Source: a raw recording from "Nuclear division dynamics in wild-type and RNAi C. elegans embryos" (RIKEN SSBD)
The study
A collection of 3D time-lapse recordings of early C. elegans embryos, either wild type or with one gene silenced by RNAi, made to measure nuclear division dynamics. This copy lists three rpb-8 RNAi embryos and four wild-type (N2) embryos.

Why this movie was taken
It is one of the three recordings after RNAi of rpb-8 (F26F4.11), a gene annotated as encoding an RNA polymerase subunit. It was not chosen for what it shows and may be uneventful. Imaging is label-free DIC: there is no fluorescent marker, and contrast comes from optical differences within the embryo. The six panels are six focal planes of the same embryo, 3.5 µm apart, in reading order, so a nucleus can pass from one panel to the next. Stated scale 0.158 µm per pixel. 180 frames, 40 s apart, from 0 to 119.3 min of recording; time since fertilisation is not recorded. Anterior is not marked. Each frame was shrunk and divided by its median brightness, so overall brightness changes over time cannot be interpreted. 17 frames are missing and appear black; these are not biological events. How strongly the gene was silenced is not stated.

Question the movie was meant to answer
When and where do nuclei divide in an early embryo after rpb-8 RNAi, and does this differ from wild type?

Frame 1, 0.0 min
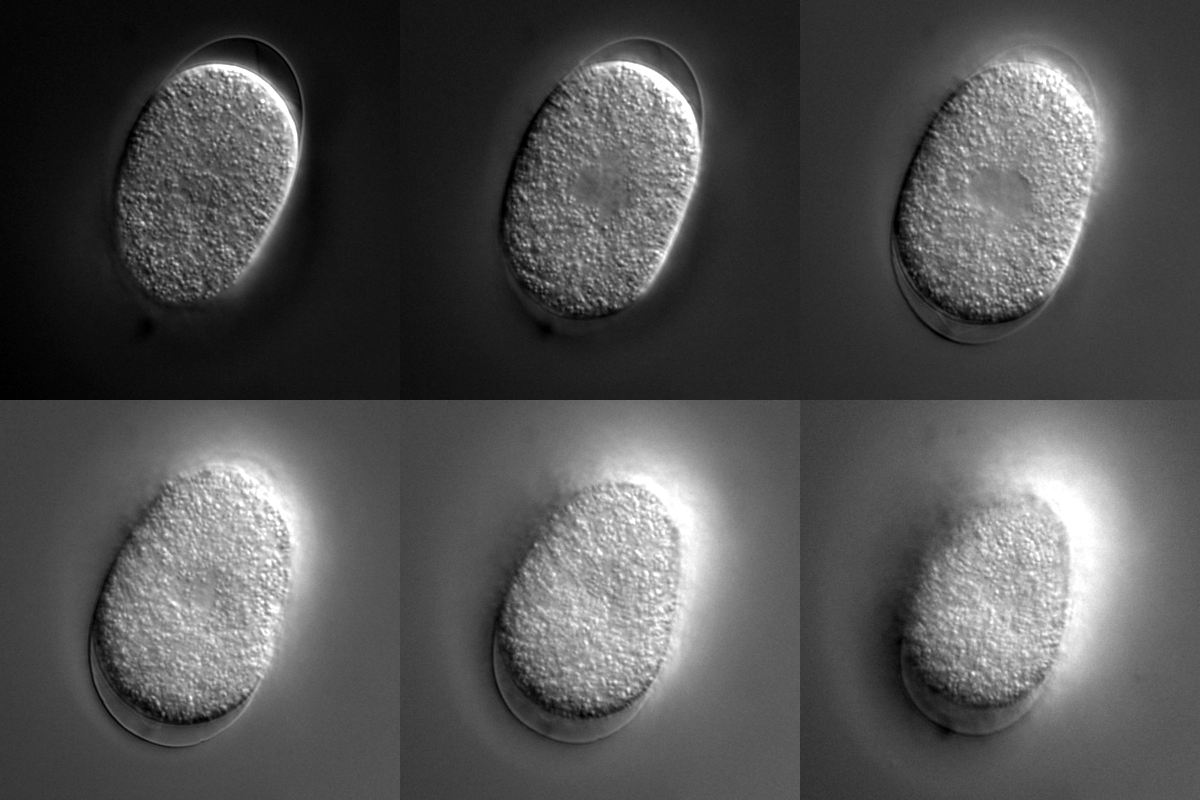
The system is a one-cell *C. elegans* embryo inside its eggshell. After fertilisation, the sperm and egg pronuclei meet, and their complex normally moves to the centre and rotates so that the spindle lies along the long axis. Cortical pulling forces then shift the spindle toward the posterior, so division yields a larger AB and a smaller P1, which go on to divide asynchronously. Yolk and other granules give the cytoplasm its rough DIC texture, while nuclei and spindles exclude them and look smooth.

The annotated rpb-8 product is an RNA polymerase subunit. From other work, the first divisions run largely on maternally supplied RNA and protein, with embryonic transcription beginning around the four-cell stage. Depletion might therefore affect later cycle timing and gastrulation more than the first cleavage, unless it also impaired the mother's germline. The recording tests when and where the nuclei divide.

The zygote is now undivided, with no furrow. A single granule-poor area lies near its centre, clearest in the third plane and fainter in the second and fourth. It lacks a crisp nuclear outline and extends roughly across the long axis, so the zygote is probably near nuclear envelope breakdown or early in mitosis, with a spindle not yet aligned. Closely joined, out-of-focus pronuclei remain possible.

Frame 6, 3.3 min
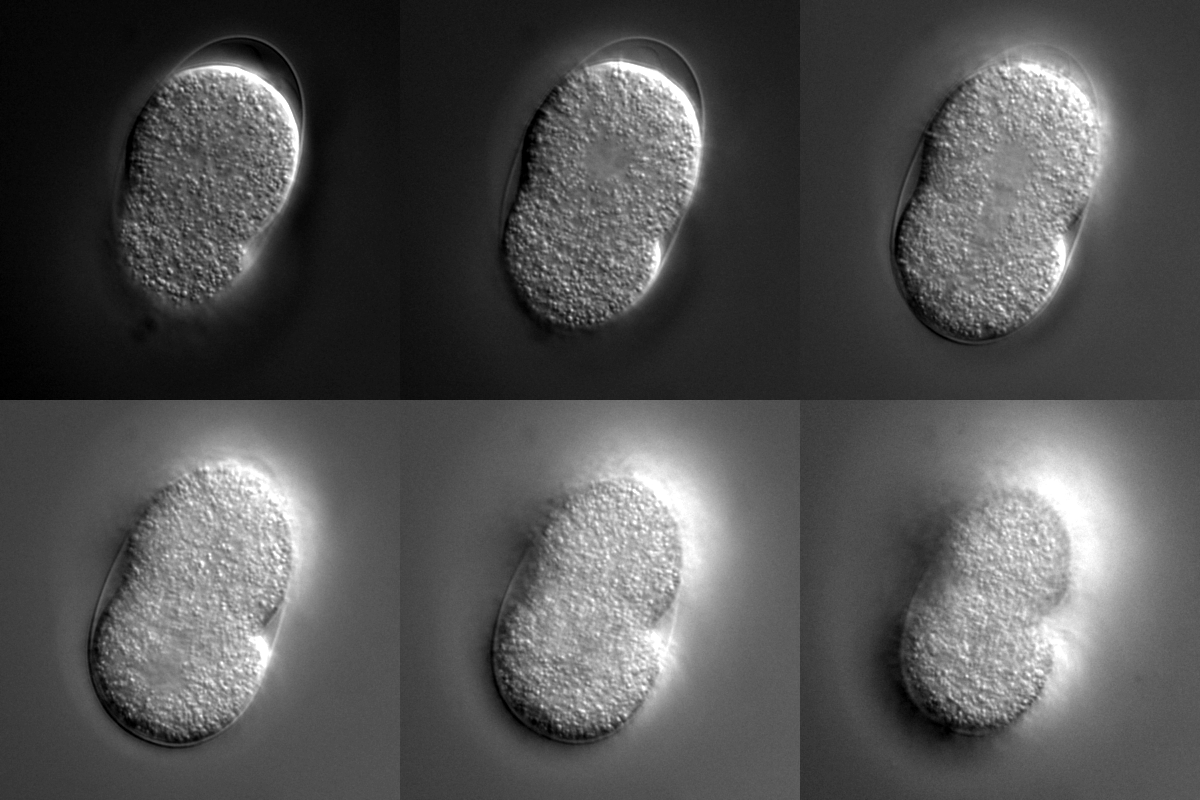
The zygote has gone through chromosome segregation and begun cytokinesis. The single central clear zone first lengthened along the long axis, then resolved into two granule-poor regions toward opposite poles: one in the second and third planes of one half, the other fainter in the fourth plane of the other half. The spindle therefore probably tilted through depth. This favours a zygote already in mitosis at the start over closely joined pronuclei.

Meanwhile the cell elongated, closing the gap at one eggshell pole. A shallow indentation at 2.7 min became a clear furrow by 3.3 min, deeper on one flank. In other work, spindle signals activate RhoA, whose actomyosin ring often closes unevenly.

The furrow lies off-centre in the middle planes, so the half containing the shallower clear region is probably AB and the other P1; the oblique furrow makes this tentative. The embryo visibly retains the machinery to segregate and start cleaving, as expected from maternal supplies, though knockdown strength is unknown.

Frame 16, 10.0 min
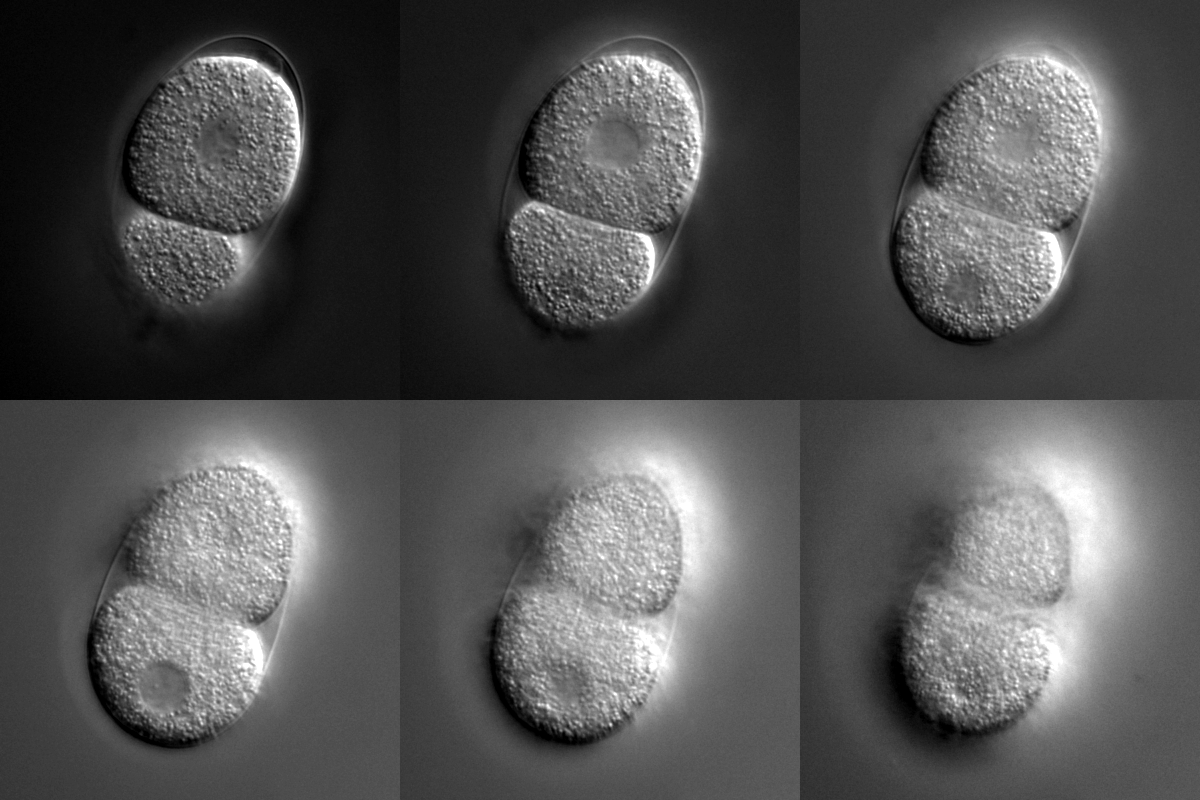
The embryo completed its first cleavage and both daughters entered interphase. The furrow had cut most of the way through by 4.7 min, and a boundary separated the cells by 5.3 min. The upper-plane cell is larger and its nucleus now broader, strengthening its identification as AB and the other as P1. At 4.7 min P1 also held a clear band across the long axis, probably the flattened posterior aster known from other work.

By 6.7 min smooth, rounded nuclei had appeared on the division-plane side of the clear zones, as expected when chromatin trails the spindle poles. Both then enlarged, probably by importing protein through rebuilt envelopes as chromatin decondensed. AB's nucleus moved to its cell's centre, while P1's moved away from the shared boundary and now lies toward the far pole, clearest in the fourth plane. Microtubule forces on attached centrosomes probably drive these movements.

Neither nucleus has visibly broken down, so AB–P1 asynchrony cannot yet be judged. Reassembly of one nucleus per cell shows no obvious defect after rpb-8 RNAi.

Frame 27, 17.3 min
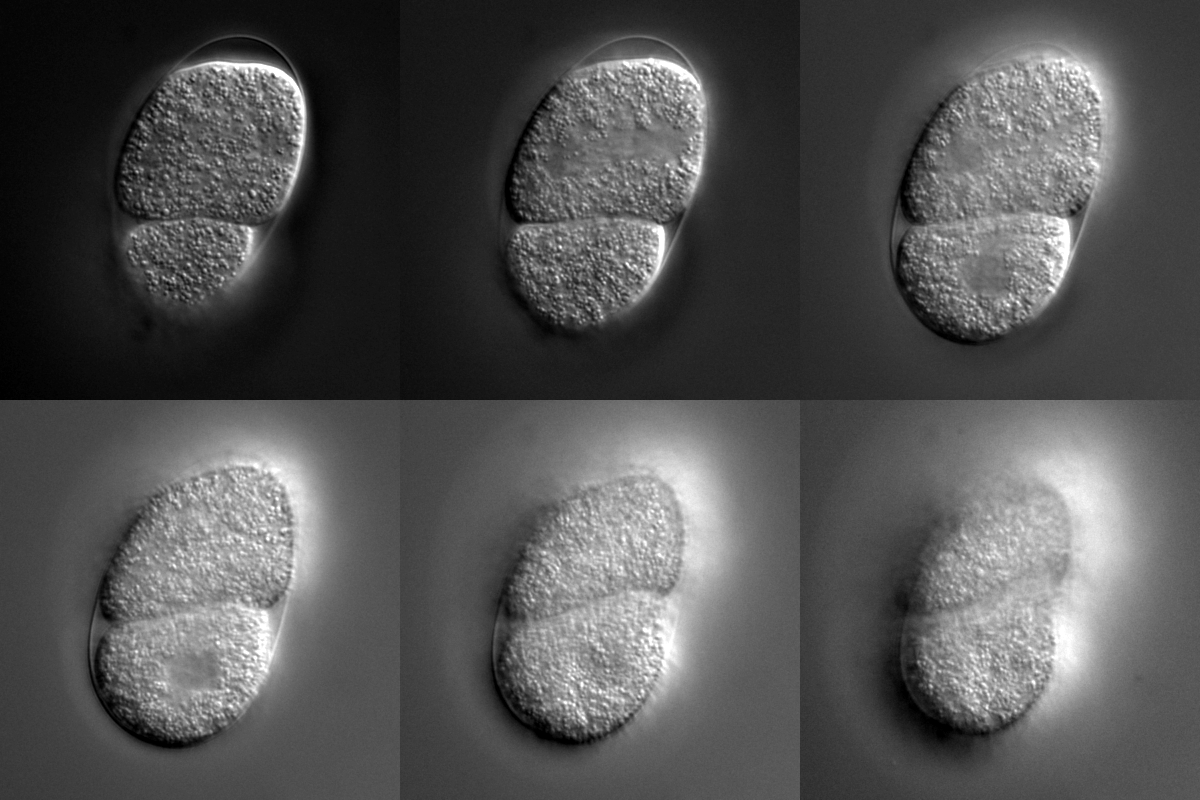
AB has entered mitosis ahead of P1, giving the first direct evidence of asynchronous division in this embryo. AB's nucleus enlarged until about 13 min, lost its crisp outline by 16.0 min, and by 17.3 min has been replaced by a granule-poor band across the embryo's short axis. The band has widened clear areas near both flanks, probably spindle poles in anaphase. One end is clearest in the second and third planes and the other reaches the first, so the spindle is slightly tilted. AB has broadened along this axis and flattened against P1, but has no clear furrow.

P1's nucleus moved from the far pole to the cell centre and stayed sharply bounded at 16.0 min. It is now a diffuse clear zone in the third and fourth planes, probably at envelope breakdown. In other work, P1's nucleus–centrosome complex rotates as it moves, but its centrosomes cannot be followed here. AB's lead matches normal AB–P1 order, probably reflecting inherited polarity and cell-cycle regulators, and shows no obvious rpb-8 RNAi effect.

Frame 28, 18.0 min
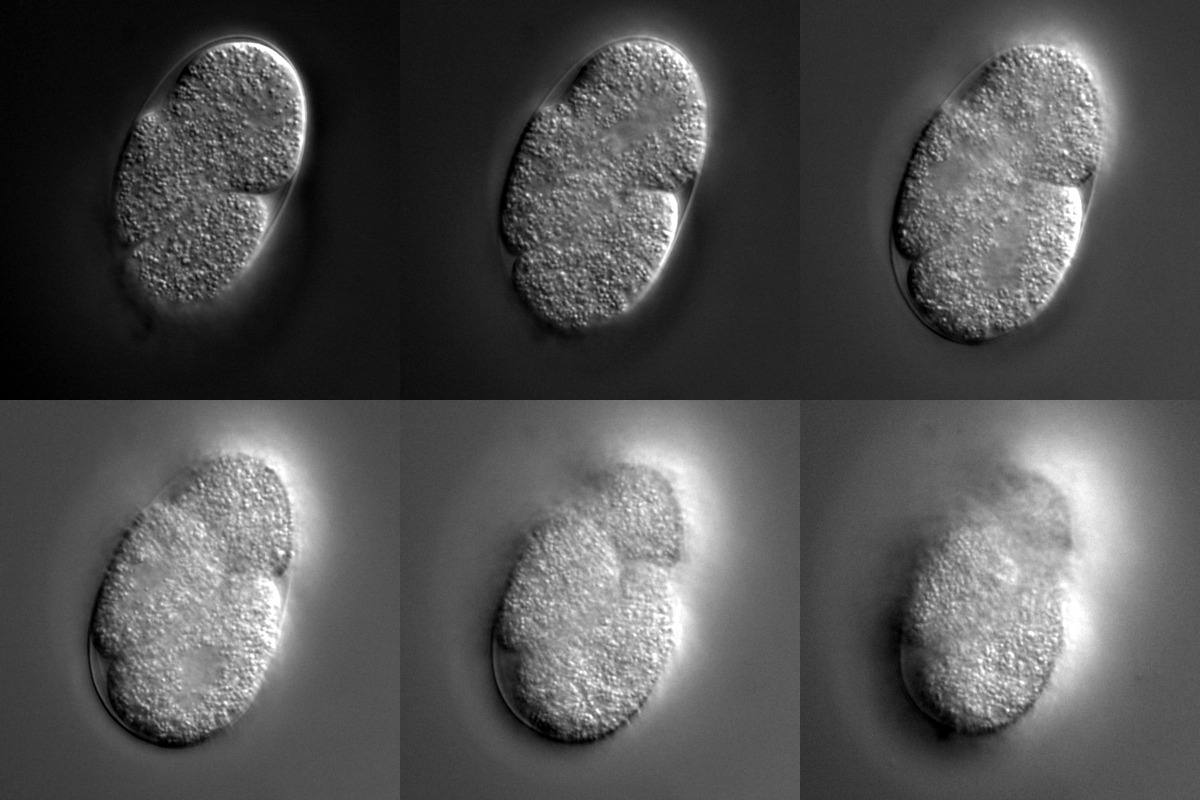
AB has begun cytokinesis while its elongating anaphase spindle skews from the short axis toward the long axis. Within 40 s one spindle-pole clear area has moved toward the anterior end (second plane) and the other backward along the opposite flank (third plane). A new notch between them on AB's outer flank marks the furrow, still incomplete. The future ABa has filled the gap at the anterior eggshell pole, while the future ABp slides past P1, tilting their once-transverse boundary.

A lengthening spindle in a rigid shell probably forces this oblique packing, perhaps aided by cortical flows. In wild type, this skew reveals the dorsal–ventral axis: ABp marks dorsal, and P1's displacement to the opposite side prefigures ventral EMS.

P1's clear zone has become elongated, roughly along the long axis, in the third plane. It probably holds a spindle before anaphase, roughly perpendicular to AB's original axis, with no furrow. AB's lead and this skew still resemble normal development.

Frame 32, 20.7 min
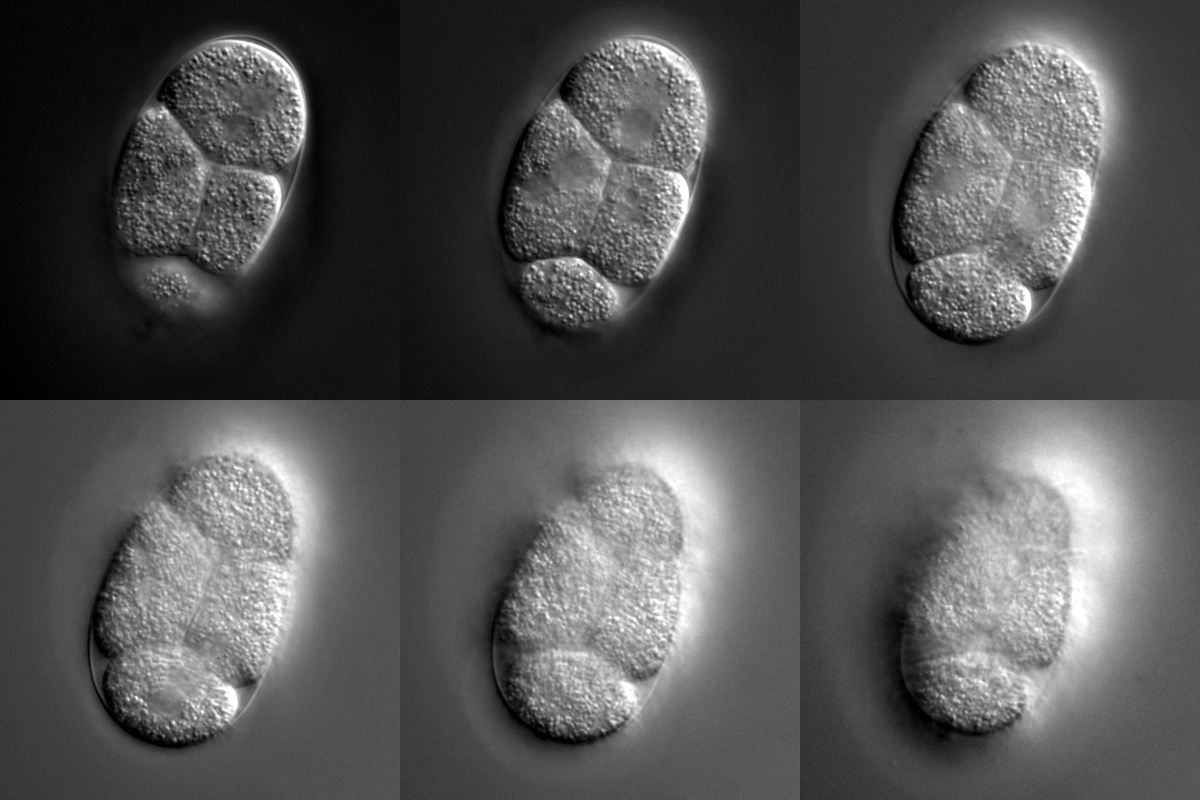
P1 has divided about 2–3 min after AB, taking the embryo to the four-cell stage. By 19.3 min a straight boundary separates ABa from ABp. P1 had no distinct furrow at 20.0 min, yet by 20.7 min a deep cleavage has cut off P2 at the posterior pole, leaving EMS on the flank opposite ABp. EMS's clear zone lies in the third plane and P2's in the fourth, so P1's spindle probably tilted slightly through depth. P2 looks smaller than EMS, consistent with another unequal division.

ABa and ABp are rebuilding nuclei near their shared boundary, clearest in the second plane.

The cells now form the normal diamond: ABp touches P2, but ABa does not. In wild type, this contact lets P2's Notch ligand set ABp apart from ABa, while P2 also signals to EMS. Embryonic transcription normally starts about now in somatic cells and stays repressed in P2, so later cycles should better test rpb-8 loss. Division so far appears intact.

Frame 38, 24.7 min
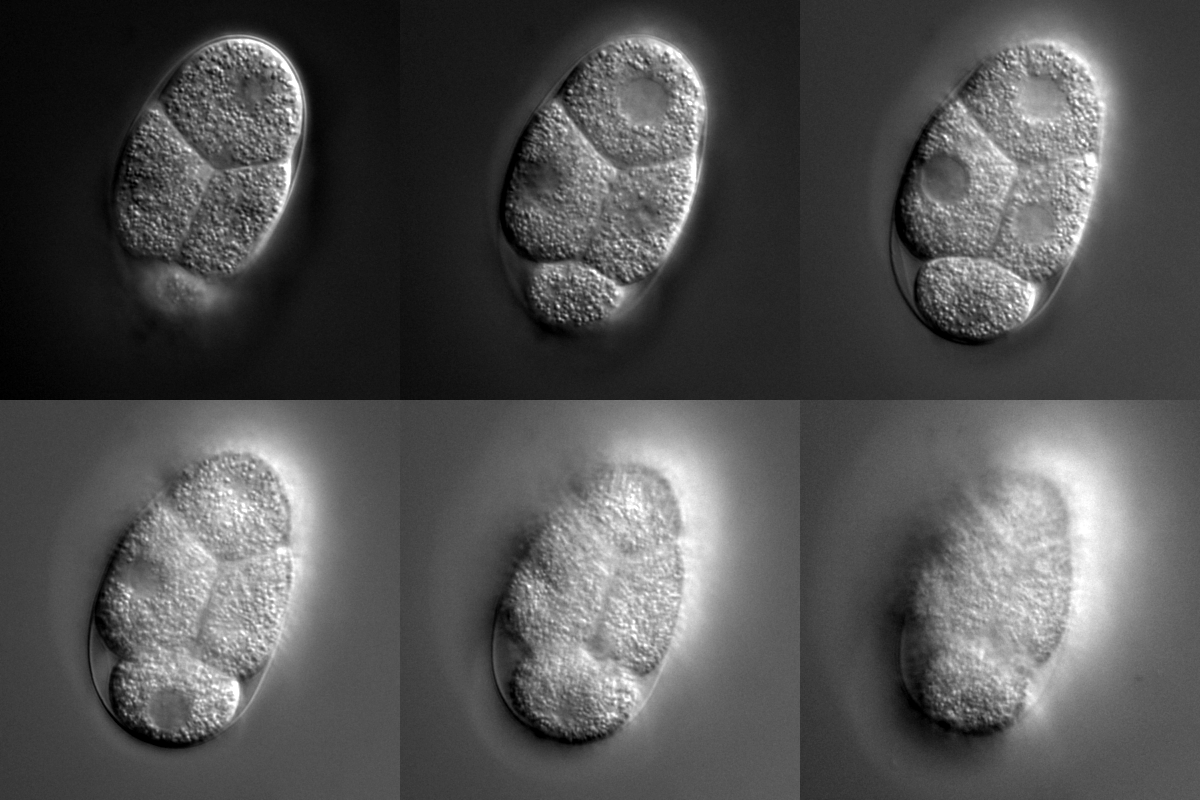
All four cells have entered interphase and rebuilt nuclei, with no nuclear breakdown or new furrow. ABa and ABp did so first, in keeping with AB's earlier division, and ABa's nucleus is now the largest. EMS and P2 followed, with a smooth nucleus in the third plane for EMS and a smaller one in the fourth for P2. Nuclear import and chromatin decondensation probably drive this growth.

The nuclei also moved away from their birth sites. ABa's nucleus left the ABp boundary for the centre of its cell, while ABp's moved toward the outer flank and sank from the second plane to the third between about 22.7 and 24.7 min. EMS's nucleus moved inward from near P2. Microtubule pulling on attached centrosomes probably repositions them.

The diamond arrangement and ABp–P2 contact persist, allowing Notch signalling, which DIC cannot show. Normal-looking nuclei do not reveal whether transcription has begun; the coming division times remain the better test of rpb-8 loss.

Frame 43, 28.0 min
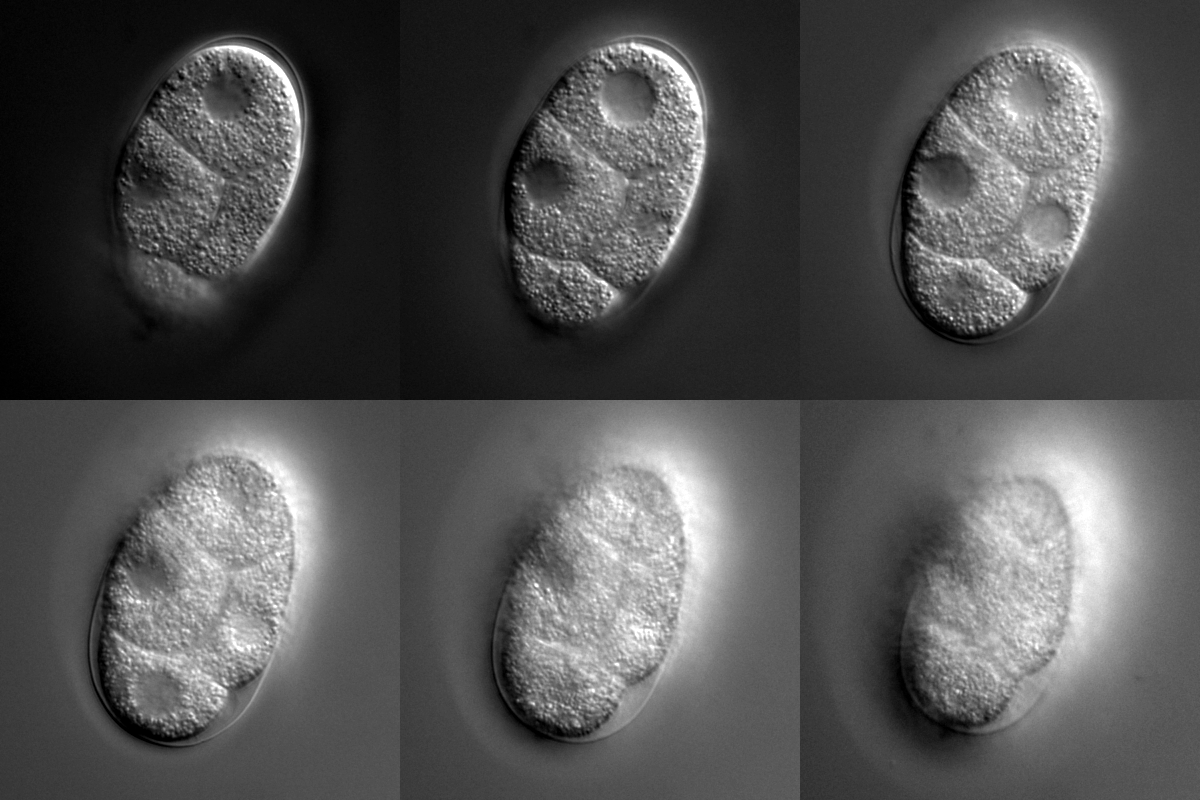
All four cells remain in interphase, now about 10 min after AB divided. Their nuclei are still bounded, with no breakdown or new furrow. The ABa, ABp and EMS nuclei have grown modestly, probably through continued import and DNA replication before mitosis. ABa's nucleus has risen, now visible in the first plane as well as the second. ABp's is clearer in the second plane, partly reversing its earlier sinking. EMS's has moved toward its outer flank, while P2's remains smaller and faint in the fourth plane.

Meanwhile the cells press together more closely. From about 26 min the notch between ABp and P2 shallowed as P2 moved toward ABp's flank, their contact broadening and curving. A gap opened beside EMS and P2 on the opposite side, and a narrow one at the anterior pole. Adhesion and cortical tension probably drive this rearrangement, which keeps P2 touching both its signalling targets. It shows no obvious rpb-8 RNAi defect.

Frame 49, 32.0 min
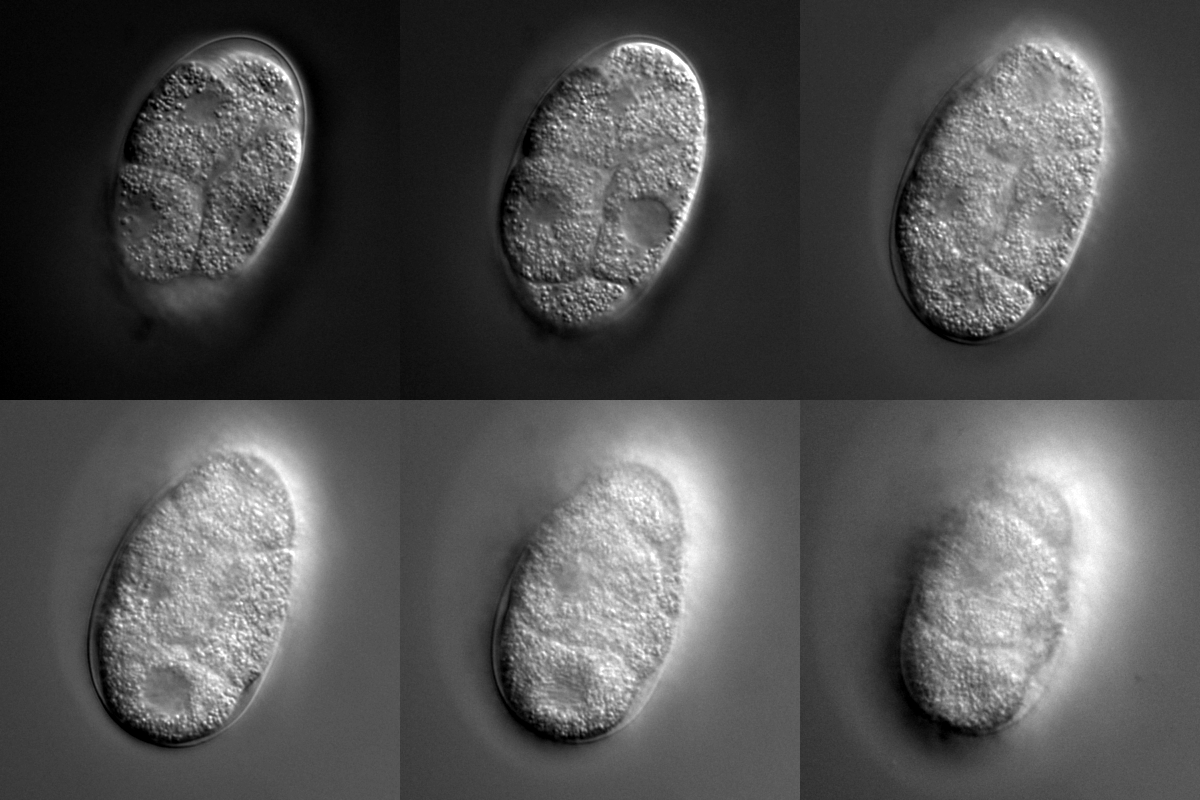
ABa and ABp have entered mitosis together and are dividing, while EMS and P2 still have bounded nuclei. Both AB nuclei lost their crisp outlines over about 28.7–30.7 min, probably at envelope breakdown. By 31.3 min each cell had a clear area in the first plane, and by 32.0 min a notch separates two lobes at the anterior end, with paired bulges also visible in the sixth plane. Their spindles therefore probably ran through depth, the normal left–right direction.

The deeper lobes sit further forward than the upper ones. In wild type, cortical actomyosin flows skew these spindles so that the left daughters shift anteriorly, establishing handed asymmetry. If the first plane is nearest the viewer, this skew looks normal, but incomplete furrows leave it provisional.

As the AB cells reshaped, EMS's nucleus rose from the third plane to the second. The roughly 14-minute interval since AB's furrow began, and AB's lead over EMS and P2, suggest no gross cell-cycle block after rpb-8 RNAi; subtler delay needs the wild-type recordings.

